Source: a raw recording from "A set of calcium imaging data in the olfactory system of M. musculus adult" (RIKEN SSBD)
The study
In vivo two-photon GCaMP imaging of the adult mouse olfactory system, covering sensory neuron cell bodies, their axon terminals in glomeruli, and mitral/tufted cell dendrites and cell bodies. The collection compares activity during nasal airflow (natural breathing, artificial sniffing or continuous flow) and during odors at several dilutions.

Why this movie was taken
It is trial 3 at airflow rate 100 (probably mL/min) in field anterior2, one of repeated trials at rates including 100, 200 and 300. It shows mitral/tufted cell dendrites in olfactory bulb glomeruli; the GCaMP variant is not recorded. Both panels show the same 509 x 509 µm field (1.99 µm per pixel). Left: fluorescence in gray, fixed contrast. Right: dF/F against the mean of 0-9 s; black no change, red +30%, yellow +80%, white +150% or more, blue -25%, cyan -50%. Frames are 0.429 s apart, 0.0 to 44.2 s of a 45 s recording, as a 3-frame running mean. Stimulus times are not recorded; onset near 13 s is an estimate for the series, offset is unknown. There is no breathing trace and no motion or bleaching correction, so tissue shifts can mimic dF/F changes. Sniffs are not resolved; fast flicker may be aliasing.

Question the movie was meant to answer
Does calcium in the mitral/tufted dendrites change during nasal airflow at this rate, and if so where, when and in which direction?

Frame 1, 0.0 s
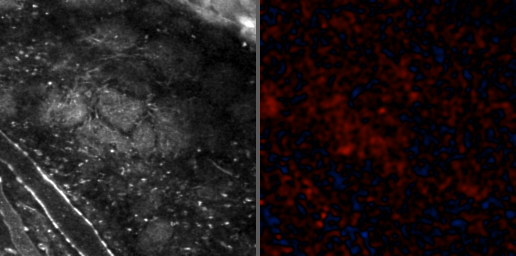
The mitral and tufted cells, the bulb's output neurons, send apical dendrites into glomeruli, where each branches into a tuft and receives glutamate from the axons of sensory neurons that share one odorant receptor. Calcium enters the tufts through glutamate receptors and voltage-gated channels, so GCaMP reports synaptic drive and spiking together, while periglomerular and short-axon cells restrain both the axon terminals and the tufts. Here the tufts fill a cluster of rounded glomeruli, roughly 60 to 100 µm across, separated by darker borders, with fine dendrites running between them; a large blood vessel with bright walls crosses the tissue nearby.

In other work, many olfactory sensory neurons also respond to mechanical force, so airflow alone can drive or, through inhibition, suppress particular glomeruli. The trial tests which happens here.

At present the tufts are in their pre-stimulus state. The central cluster sits slightly above its 0-9 s mean, mostly well under +30%, and the rest is a fine mix of small rises and falls, largely noise. The excess could be weak ongoing or breathing-linked input, but early bleaching or a slight tissue shift could also produce it. No glomerulus stands out as strongly active, and its resting brightness cannot show this, since expression and tuft density also set it.

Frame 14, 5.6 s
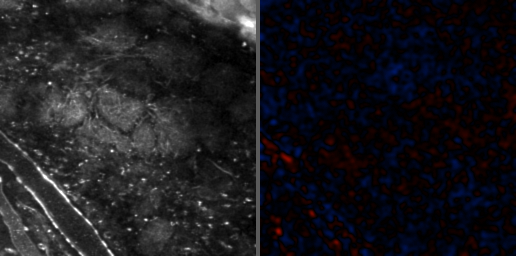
The tufts stay near their resting calcium level, with no sustained excitation or suppression. The slight excess over the central cluster had gone within about 1 s, too fast for the gradual bleaching I suggested earlier; a brief bout of input, a small tissue shift or a start-of-scan effect fits better.

What remains is weak and local. Around 3.9 s a dim glomerulus bordering the bright cluster, with the dendrite-rich tissue beside it, rose modestly while the adjoining bright glomerulus did not. The rise was gone by 4.7 s, and that glomerulus now sits slightly below its mean. Such patchy ups and downs could be spontaneous or breathing-driven input, probably undersampled here, but they are barely above noise. Small focal displacement is also possible: paired rises and falls along the vessel walls indicate that the tissue moves.

This gives the resting variability that any airflow response must exceed.

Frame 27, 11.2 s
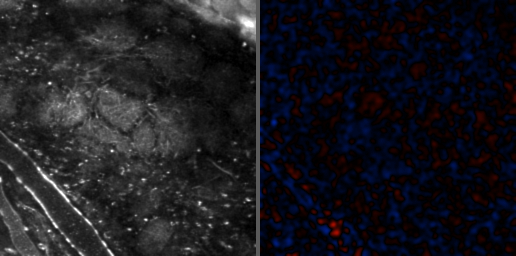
The mitral/tufted tufts are still fluctuating weakly around rest, but the fluctuations now follow single glomeruli. The isolated glomerulus away from the cluster was slightly above its mean at 7.3 s, fell about 5% below it from 8.6 to 10.3 s and is near baseline now. The large bright glomerulus in the central cluster rose at about 9.4 s, held about 2-3% above its mean until 10.7 s, mainly in one part of its tuft, and is already fading. The dim glomerulus bordering the cluster also dipped by about 4% around 6.9 s.

Their glomerular outlines and persistence over several frames make pure noise less likely than I suggested earlier, although each change is only a few percent when averaged over a glomerulus. Their different timing also argues against a field-wide brightness drift, though local focal movement remains possible. Each glomerulus probably receives its own slow mix of spontaneous or breathing-linked sensory input and periglomerular inhibition, but the two opposite signs do not show that one inhibits the other.

Because this precedes the estimated airflow onset, a real response should be larger, longer or shared by more glomeruli.

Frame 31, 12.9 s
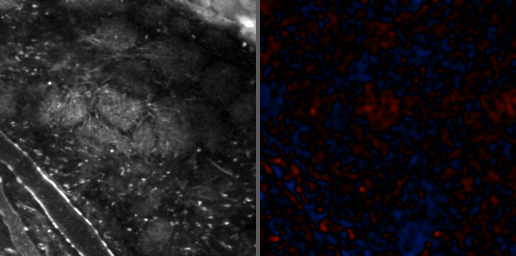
The tufts in the large bright central glomerulus are taking up calcium again. Their signal had returned to baseline by 11.6 s, began to rise patchily at 12.0 s, and by 12.4-12.9 s was raised by about 4% across much of the glomerulus. Over the same second the isolated glomerulus away from the cluster dipped about 4% below its mean, and a dim glomerulus at the far edge of the field rose by a similar amount only in the last frame.

The first two changes repeat the pairing seen around 9-10 s at similar size, so recurring spontaneous or breathing-linked input to the central tufts, with reduced input or more periglomerular inhibition at the isolated one, is possible. A repeated focal shift could also give opposite signs. Because airflow onset is only estimated near 13 s, and frame averaging spreads events by about one frame, this could also be the start of a response. Persistence, growth or recruitment of more glomeruli would favor that.

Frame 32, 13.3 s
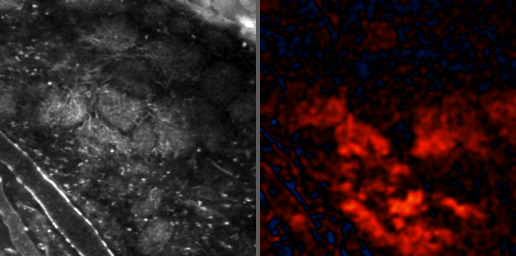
Mitral/tufted tufts in many glomeruli have now taken up calcium almost together, the first change here that clearly exceeds resting variability. Within one frame, the bright glomerulus on the vessel side of the cluster, the one below the large central glomerulus and the tufts on the cluster's far side rose by about 15-20% on average. The isolated glomerulus reversed from its dip to about 20%, and the smaller one beside it rose most, to about 33%. The tissue brightens in place, so displacement is unlikely.

Timing fits airflow onset, probably through synchronous glutamate release from mechanically sensitive sensory axons. In other work, airflow drove sensory axons in about half of glomeruli and mitral-cell dendrites in about 80% [PMC13116878]. The three other trials at this rate start within a frame of the same time, which a spontaneous breath would not do.

The still-quiet upper field is probably not spared: the rise grows smoothly from the middle of the image downward, as expected if the scan passed the upper rows before the input arrived. Two glomeruli lag even beside responding neighbours: the large central one stays at about 4%, where it was before, and the small one beside it stays at baseline. Whether their input is weaker or later cannot be told from this frame.

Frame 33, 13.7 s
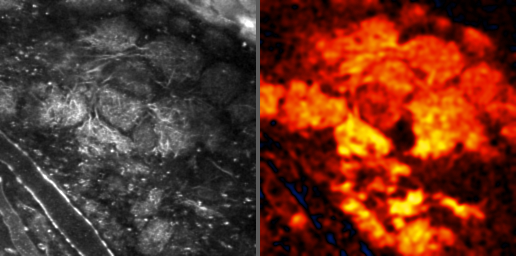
The mitral/tufted tufts are now taking up calcium in nearly every glomerulus. The glomerulus below the large central one, the far-side tufts and the isolated glomerulus with its smaller neighbour reach roughly 60-80%, while upper-field tufts jump from baseline to about 25-50%. Dendrites linking glomeruli also brighten, so calcium extends beyond the tufts, probably carried by spikes. This growth and spread favour broad airflow-driven input over a spontaneous fluctuation.

The upper field's quick arrival confirms that its lag was mostly scan timing, so onset order across the field says little about the circuit.

Scan timing cannot explain two exceptions. The large central glomerulus reaches only about 25-30%, weakest in its core, and the small one beside it only about 6% between strongly active neighbours. Their sensory axons may be less mechanosensitive, or periglomerular inhibition stronger; without a clear drop, the frames cannot distinguish these.

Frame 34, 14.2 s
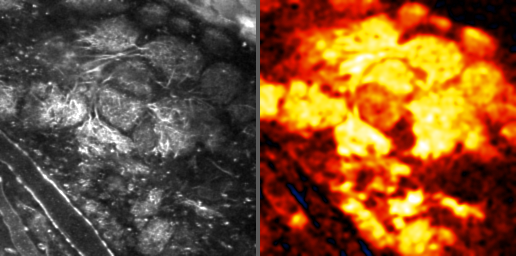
The mitral/tufted tufts are still loading calcium, and upper-field glomeruli have roughly doubled from about 25-50% to 55-100%, most now close to those that led. The isolated glomerulus and its neighbours in the lower field gained proportionally less, so their response is probably nearing its peak. This catch-up fits scan timing, rather than different wiring, as the reason the upper field lagged. Frame averaging stretches a sudden step over three frames, so the true rise is probably faster than it looks.

The dendrite bundle crossing the upper cluster now reaches about 100%, at least matching the tufts it passes. Strong calcium along the shafts fits action potentials spreading through the apical dendrites, though local synaptic entry may add to it.

The large central glomerulus has climbed to about 50%, still lowest in its core, and its small neighbour to about 20%, which could be scattered or out-of-focus light. Neither falls below rest, so weak drive, or drive capped by periglomerular inhibition, fits better than net suppression.

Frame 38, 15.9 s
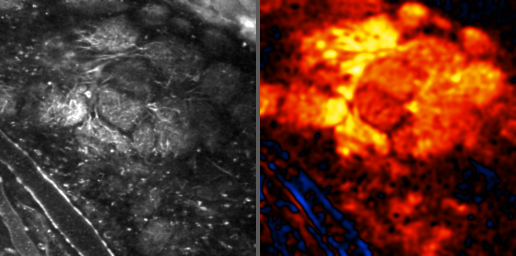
Most mitral/tufted tufts peak at about 14.6 s, with many upper-cluster tufts above 100%, then lose calcium quickly; the lower field had already peaked at 14.2 s. By 15.9 s most of the cluster is down to roughly 30-50% and the lower field to about 20-30%. Drive has therefore fallen sharply. If airflow continues, receptor adaptation, reduced transmitter release or periglomerular inhibition could explain this; a brief pulse would look the same.

Decay differs between sites. The dendrite bundle, its upper tufts and the inner edge of the vessel-side glomerulus still hold about 70-90%, while that glomerulus's outer part has fallen to about 40%. Two compact bodies, one beside that glomerulus and one on the far side, peak only at 15.4-15.9 s, near 95-105%, when the tufts are already falling.

The small glomerulus beside the large central one peaks late too, reaching nearly 40% at 15.0 s as its neighbours begin to fall, then dropping to just under 30%. That argues against scattered light, which I suggested earlier, and favours a weak, slightly delayed response of its own.

The two walls of the large vessel begin to move apart, from about 43 to 45 µm, which points to dilation rather than tissue shift.

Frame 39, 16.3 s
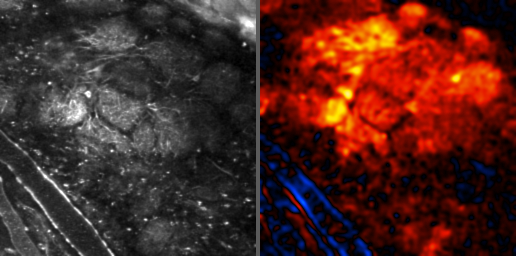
The mitral/tufted tufts are still clearing calcium, with no new recruitment. The far-side lower tufts roughly halve within one frame, from about 41% to 23%. That is probably close to the indicator's own decay, implying little remaining drive there.

Decay remains uneven. The inner edge of the vessel-side glomerulus holds about 70% and the upper tufts about 30-60%, while the compact bodies beside the vessel-side glomerulus and on the far side still stand at about 100% and 85%. Continued firing or slower local clearance could sustain them. The large central glomerulus, at just under 30%, falls more slowly than its neighbours, so its calcium is now no lower than theirs; slightly prolonged input is plausible.

The large vessel widens further, to about 46 µm from 43 µm at rest, with its walls moving in opposite directions. This is probably functional hyperaemia, in which active glomeruli drive dilation of feeding arterioles, as known in the bulb [PMC8270975]. Dim tissue beyond the cluster's lower far edge slips slightly below rest; weak suppression, darkening by extra blood or a focal shift are all possible.

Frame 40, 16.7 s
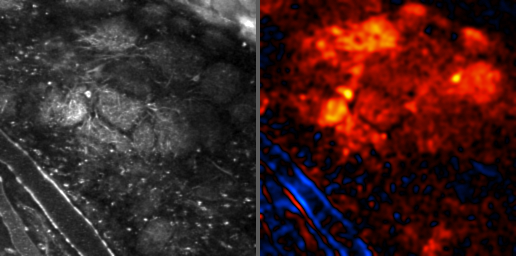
The mitral/tufted tufts are still clearing calcium, with no new drive visible. Upper-cluster tufts and the inner part of the vessel-side glomerulus fall to roughly 45-55%, while tissue around the cluster's core falls to about 15%. The large central glomerulus now falls too, to just under 20%, so any prolonged input I proposed there is fading.

Two compact spots decline only slowly, holding about 80-90%: one beside the vessel-side glomerulus and one on the far side. Each matches a small bright body, about 10-15 µm across, where dendrites meet, so a tufted cell body is likely. Cell bodies have less membrane per volume than fine dendrites and generally load and clear calcium more slowly, which fits their late peak; lasting signal need not mean continued firing, though that remains possible.

The large vessel keeps widening, to about 47 µm, lagging the calcium peak by about 2 s as a blood-flow response to this activity would. Sub-baseline patches along the cluster's lower border are small and scattered, too weak to establish suppression.

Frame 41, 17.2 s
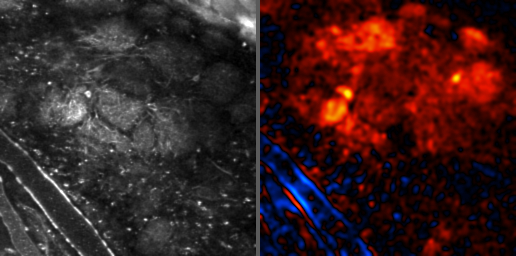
The mitral/tufted tufts are still clearing calcium, but the inner part of the vessel-side glomerulus is now falling more slowly than the rest. It holds about 50%, and the compact body beside it about 80%, while upper-cluster tufts drop from about 47% to 38%. Slow clearance in a cell body cannot explain a tuft that also persists. If that body is a tufted cell feeding this glomerulus, continued firing or lingering sensory input could sustain both; the connection is not visible here. The far-side body declines similarly, to about 70%, so both bodies may simply clear slowly.

The small glomerulus beside the large central one is back at rest while neighbouring tissue remains raised by about 15%. Weak drive that has already ended explains this without inhibition, which the frame does not show.

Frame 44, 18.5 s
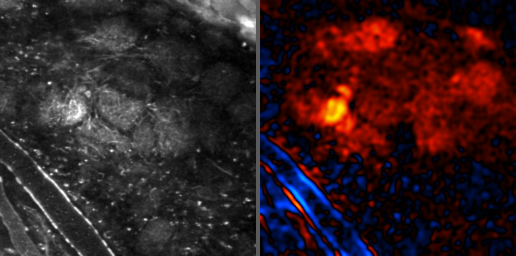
Calcium in part of the vessel-side glomerulus is rising again, so its mitral/tufted tufts are receiving renewed drive rather than only clearing calcium slowly. Its inner part climbs from about 48% to 63%, within its own outline. The far-side lower tufts rise slightly at the same time, to nearly 20%, while upper-cluster tufts decline to about 25-30%. Input from continuing airflow or local excitation is probable. Because two distant sites rise together, the rise may be a shared sniff or breathing rhythm sampled too slowly to resolve, rather than an event of one glomerulus.

The compact body beside it falls from about 80% to 45%, and the far-side body from 70% to about 30%. These opposite courses weaken my suggestion that shared firing sustained the neighbouring body and tuft; both bodies seem to be clearing slowly.

The small glomerulus beside the large central one is within 1% of rest, so suppression is not established.

The large vessel has widened to more than 48 µm while most glomeruli have quietened, as expected of a slower blood-flow response.

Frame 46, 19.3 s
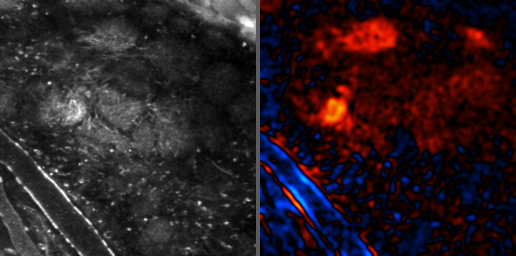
Mitral/tufted activity is narrowing to a few glomeruli while the rest of the network returns toward rest. The upper glomerulus holds about 25-30%, and a small patch at the far upper edge about 20%, while the round far-side glomerulus roughly halves from about 20% to 9% and the tissue between glomeruli fades almost to baseline. A plateau beside such quick clearance is hard to explain by slow calcium removal alone, so these tufts probably still receive sensory input or local excitation, perhaps from axons that adapt less to continuing airflow.

The vessel-side glomerulus falls from its brief high of about 63% to 47%, and the far-side lower tufts from about 17% to 9%; their small rebounds ended together.

The small glomerulus beside the large central one slips to about 3% below rest. The dip is within its resting variability, though it now stands out against raised neighbours.

The large vessel reaches its widest, about 49 µm against 43 µm at rest, some 4 s after the calcium peak. A 14% dilation is modest for a bulb arteriole, where changes of nearly 30% have been measured [PMC8270975].

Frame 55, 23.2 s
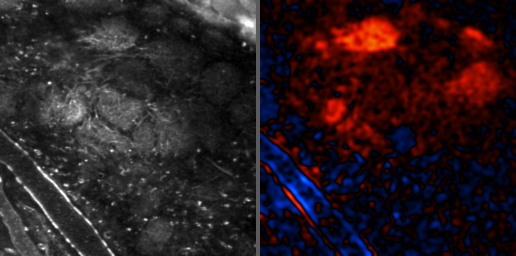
A few glomeruli are still being driven about 10 s after the estimated onset, as expected if airflow continues and their axons adapt little. The upper glomerulus does not decay but rises and falls, to about 40% at 20.6 s, 25% at 21.9 s and 37% at 23.2 s. The vessel-side glomerulus rebounds from about 30% to 45% at 21.4 s and falls to 23%, and the round far-side glomerulus climbs from 8% to 18% by 21.0 s, dips and recovers to 16%. The large central glomerulus rises briefly to about 13% at 21.4-22.3 s.

These waves come about 3 s apart and reach glomeruli later the further down the scan they lie, and similar waves recur in other trials. A sniff or breathing rhythm near two per second, sampled at this frame rate, would produce just that, so they are probably one shared rhythm rather than separate re-excitations.

The small glomerulus stays about 5-6% below rest, and its dip matches its outline while neighbours are raised. The same glomerulus dips 3-5% in the other trials at this rate, which favours weak real suppression, through periglomerular inhibition or reduced sensory input; the frames cannot separate these. The large vessel slowly narrows, to about 47 µm.

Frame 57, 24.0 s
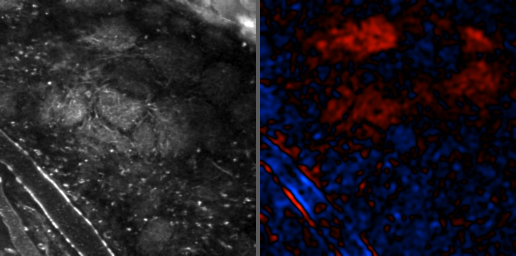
The mitral/tufted tufts that had stayed active are losing their drive together. The upper glomerulus falls from about 37% to 16%, the vessel-side tufts from 23% to 8% and the far-side glomerulus from 16% to 7%; the far-edge patch also dims, mostly after 23.6 s. This shared fall, near the indicator's own decay rate, suggests that a common input stopped. It comes at the same time, within about a frame, in the three other trials at this rate, so airflow offset about 10 s after onset is much more likely than a pause between breaths.

Dim glomeruli between the upper one and the cluster return to rest, and the lower field stays about 5% below it. Lingering inhibition or loss of baseline breathing input could do this, but bleaching or a focal shift may contribute.

The large central glomerulus is unchanged at about 7% while the others fall, and its small neighbour stays about 6-7% below rest. Neither shows a release from inhibition.

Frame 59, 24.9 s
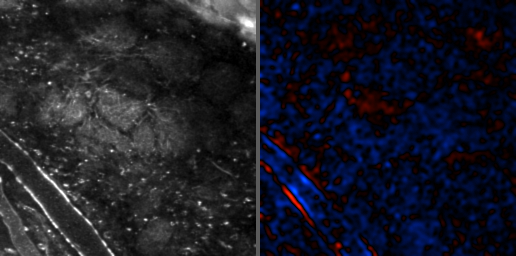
The mitral/tufted tufts have lost nearly all of their sustained excitation. The upper glomerulus falls from about 16% to baseline, and the far-side glomerulus reaches baseline within one frame. Failure to rebound strengthens the case that their common input ended, probably at airflow offset.

The cluster's lower tufts and several other glomeruli now sit roughly 3-6% below rest. Lingering periglomerular inhibition or loss of baseline breathing input could do this, but the dip also covers tissue between glomeruli, so bleaching or a focal shift may contribute.

The small glomerulus stays about 5-6% below rest but no longer stands out, because its neighbours have fallen to its level, so its dip can no longer be told from a general shift.

The large central glomerulus fades to about 2-3%, within its pre-onset fluctuations. The far-edge patch keeps about 6%, and a single cell body among the upper dendrites begins to brighten, to about 12%, as the tufts fall.

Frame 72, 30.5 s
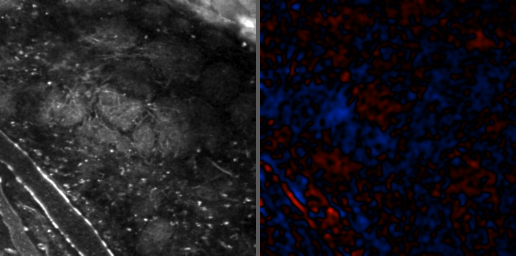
The mitral/tufted network is back near rest, but a few sites change late, after the broad excitation has gone. No glomerulus shows that excitation again for about 6 s, which fits airflow offset near 24 s.

A cell body among the upper dendrites, about 15 µm across, rises to about 27% at 26.6-27.0 s without its neighbours, then returns to baseline by 28.7 s. It does much the same, by 15-30%, in the other trials I could compare at this rate, so this is probably one cell's delayed or offset response, through release from inhibition or late local excitation, rather than chance firing.

The dim glomerulus between the cluster and the vessel goes from about 4% below rest to 6-7% above it, and a dim far-side patch rises by about 3-4%. The large central glomerulus gains about 4% by 29.6 s, much like its pre-onset fluctuations.

The inner part of the vessel-side glomerulus, one of the last to be driven, dips to about 13% below rest at 29.6 s. A smaller dip of about 7-9% comes at a similar time in other trials, so post-response suppression through periglomerular inhibition, or reduced input or firing, is plausible, though focal drift may add to it. The large vessel narrows to about 44 µm, close to rest.

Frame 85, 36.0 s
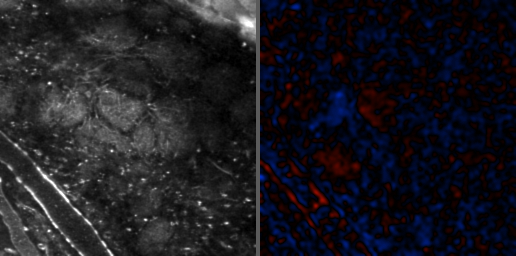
The mitral/tufted network stays near rest, with slow, weak activity in single glomeruli. The dim glomerulus between the cluster and the vessel rises to about 12% at 32.2-33.0 s, then eases to about 7%. It rises by 8-14% at a similar time in the other trials at this rate, so this is probably a late response to the stimulus, such as a rebound or delayed local excitation, rather than spontaneous input. The dim far-side patch peaks near 33.9 s at about 6% and is almost at baseline by 36.0 s.

The large central glomerulus reaches about 6% near 32.2 s, returns to about 1% by 33.9 s and rises weakly again, as it did before onset, so its changes may be spontaneous or breathing-linked. Its small neighbour gains about 4% around 32.2 s, similar to its resting variability.

The inner part of the vessel-side glomerulus stays about 9-10% below rest, so it is not yet recovering. The vessel is back to its resting width of about 43 µm, so dilation does not cause this dip. Because the same part was driven during the presumed airflow, prolonged suppression or lower firing is possible, but so persistent a dip is not seen in the other trials at this rate, so slow focal drift or local bleaching probably contributes.

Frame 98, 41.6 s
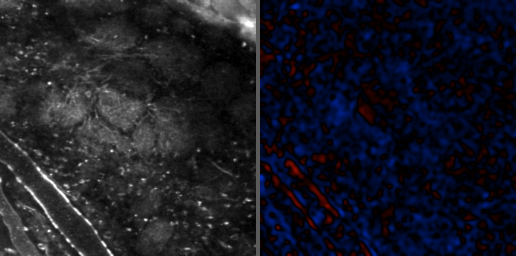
The mitral/tufted network is still at rest, with only changes of a few percent. The large central glomerulus falls from about 1% to 3-4% below rest by 37.3-38.2 s, is back near rest at 39.9 s and stays within about 1% of it, though a faint rise remains along its vessel-side edge at 41.6 s. One image repeats from 37.7 to 38.6 s, so nothing can be read about activity in that second.

The dim glomerulus between cluster and vessel declines gradually from about 6% to baseline, so its late response is ending, and the far-side patch fades with it.

The small glomerulus beside the central one, weakly driven at onset and slightly suppressed during the presumed airflow, rises only about 3% by 40.8 s, within its resting range. This adds little; its rise to nearly 40% at 15.0 s is the better evidence that its tufts can report calcium.

The vessel-side glomerulus stays about 6-8% below rest. Much of the surrounding tissue is also 2-5% below rest, so bleaching or focal drift probably adds to that dip.

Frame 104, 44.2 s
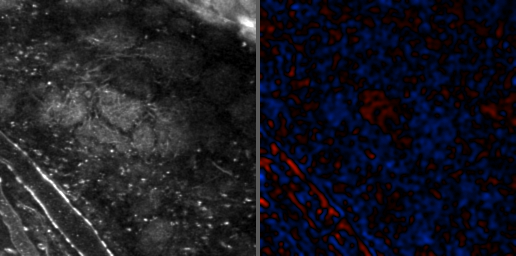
The mitral/tufted tufts end the recording in their resting regime, still fluctuating by a few percent. The large central glomerulus slips to about 3% below rest at 42.9 s, then regains calcium across much of its outline by 44.2 s, to about 3% above it. The isolated glomerulus stays about 4-6% below rest throughout, so the opposite-sign pairing seen before onset does not hold, favouring independent spontaneous or breathing-linked inputs, or simply noise at this size.

The vessel-side glomerulus deepens to about 11% below rest at 42.5 s, then partly recovers to 6-7%. Bleaching alone would not reverse, so varying input or inhibition may contribute, though focal drift remains likely.

Overall, the movie shows a fast, nearly field-wide calcium rise near the estimated airflow onset, decay to a few sustained glomeruli until about 24 s, a slower dilation of the large vessel, and a few weak late changes. Suppression is small. Repetition of onset and offset at the same times in the other trials makes airflow the likely cause, although stimulus times and breathing were not recorded.

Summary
Olfactory sensory axons release glutamate onto mitral/tufted tufts in glomeruli, while periglomerular cells restrain both. GCaMP in the tufts reports the resulting calcium from synaptic input and spikes. Until about 12.9 s, single glomeruli fluctuated by only a few percent.

From 13.3 s tufts in nearly every glomerulus gained calcium. Most peaked near 14.6 s, many in the upper cluster above 100%, and the dendrites linking glomeruli brightened too, probably through spikes spreading along them. By 15.9 s most of the cluster had fallen to 30-50% and the lower field to 20-30%, so the shared drive was brief or quickly adapted or inhibited. The large vessel then dilated, from about 43 to 49 µm at 18.9 s, and was back near rest by about 30-36 s, probably as functional hyperaemia [PMC8270975].

Activity meanwhile narrowed to the upper, vessel-side and far-side glomeruli. They rose and fell in waves about 3 s apart, probably a faster sniff or breathing rhythm sampled too slowly, and collapsed together between 23.6 and 24.9 s, suggesting that a common input ended. Afterwards one cell body rose at 26.6-27.0 s, a dim glomerulus rose to 12% near 32 s, and the vessel-side tufts stayed slightly below rest.

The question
Yes, very probably. Dendritic calcium changes, mainly upward: nearly all glomeruli rise from 13.3 s (13.3-14.6 s), then a few stay active until about 24 s (17.2-24.0 s). The large central glomerulus responds less, to about 64%, and its small neighbour least and slightly late, to 38% at 15.0 s. Decreases are weak: that neighbour sits about 5-6% below rest from roughly 20 to 24 s, and the vessel-side tufts about 10% below near 30 s. Both dips recur in other trials, but the lasting part of the second does not, so drift or bleaching may explain it.

Onset, peak and fall come within about a frame of the same times in the three other trials at this rate, so the rise is tied to the trial's stimulus rather than a chance breath. Stimulus times and breathing are still unrecorded, there is no trial without airflow, and the movie cannot separate mechanical from residual odor input. Scan timing makes the lower field appear to lead, so onset cannot be ranked across glomeruli.

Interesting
1. The broad response becomes a sparse, sustained one. Glomeruli may receive axons that adapt differently, or differ in inhibition. One trial at rate 300 starts with a similar peak but keeps far more glomeruli active until the same offset, so fast decay at rate 100 reflects weak sustained drive, not the end of flow. I am confident of the pattern, not the cause. Imaging axon terminals and tufts together at several flow rates, with breathing recorded, would test it; blocking GABA receptors would test inhibition.

2. The small glomerulus responds weakly and late between strongly active neighbours, then dips. It may have weakly mechanosensitive axons or strong periglomerular inhibition. The weak response is well supported across trials, suppression only moderately. An odor that drives this glomerulus and local GABA block would separate these.

3. Some sites respond after the airflow seems to end: one cell body near 26.6 s and a dim glomerulus near 32 s, both repeated in other trials at this rate. They could be released from inhibition or excited late by local circuits. The events are fairly certain, the cause is not. Varying airflow duration, and recording from the body, would show whether they follow offset.

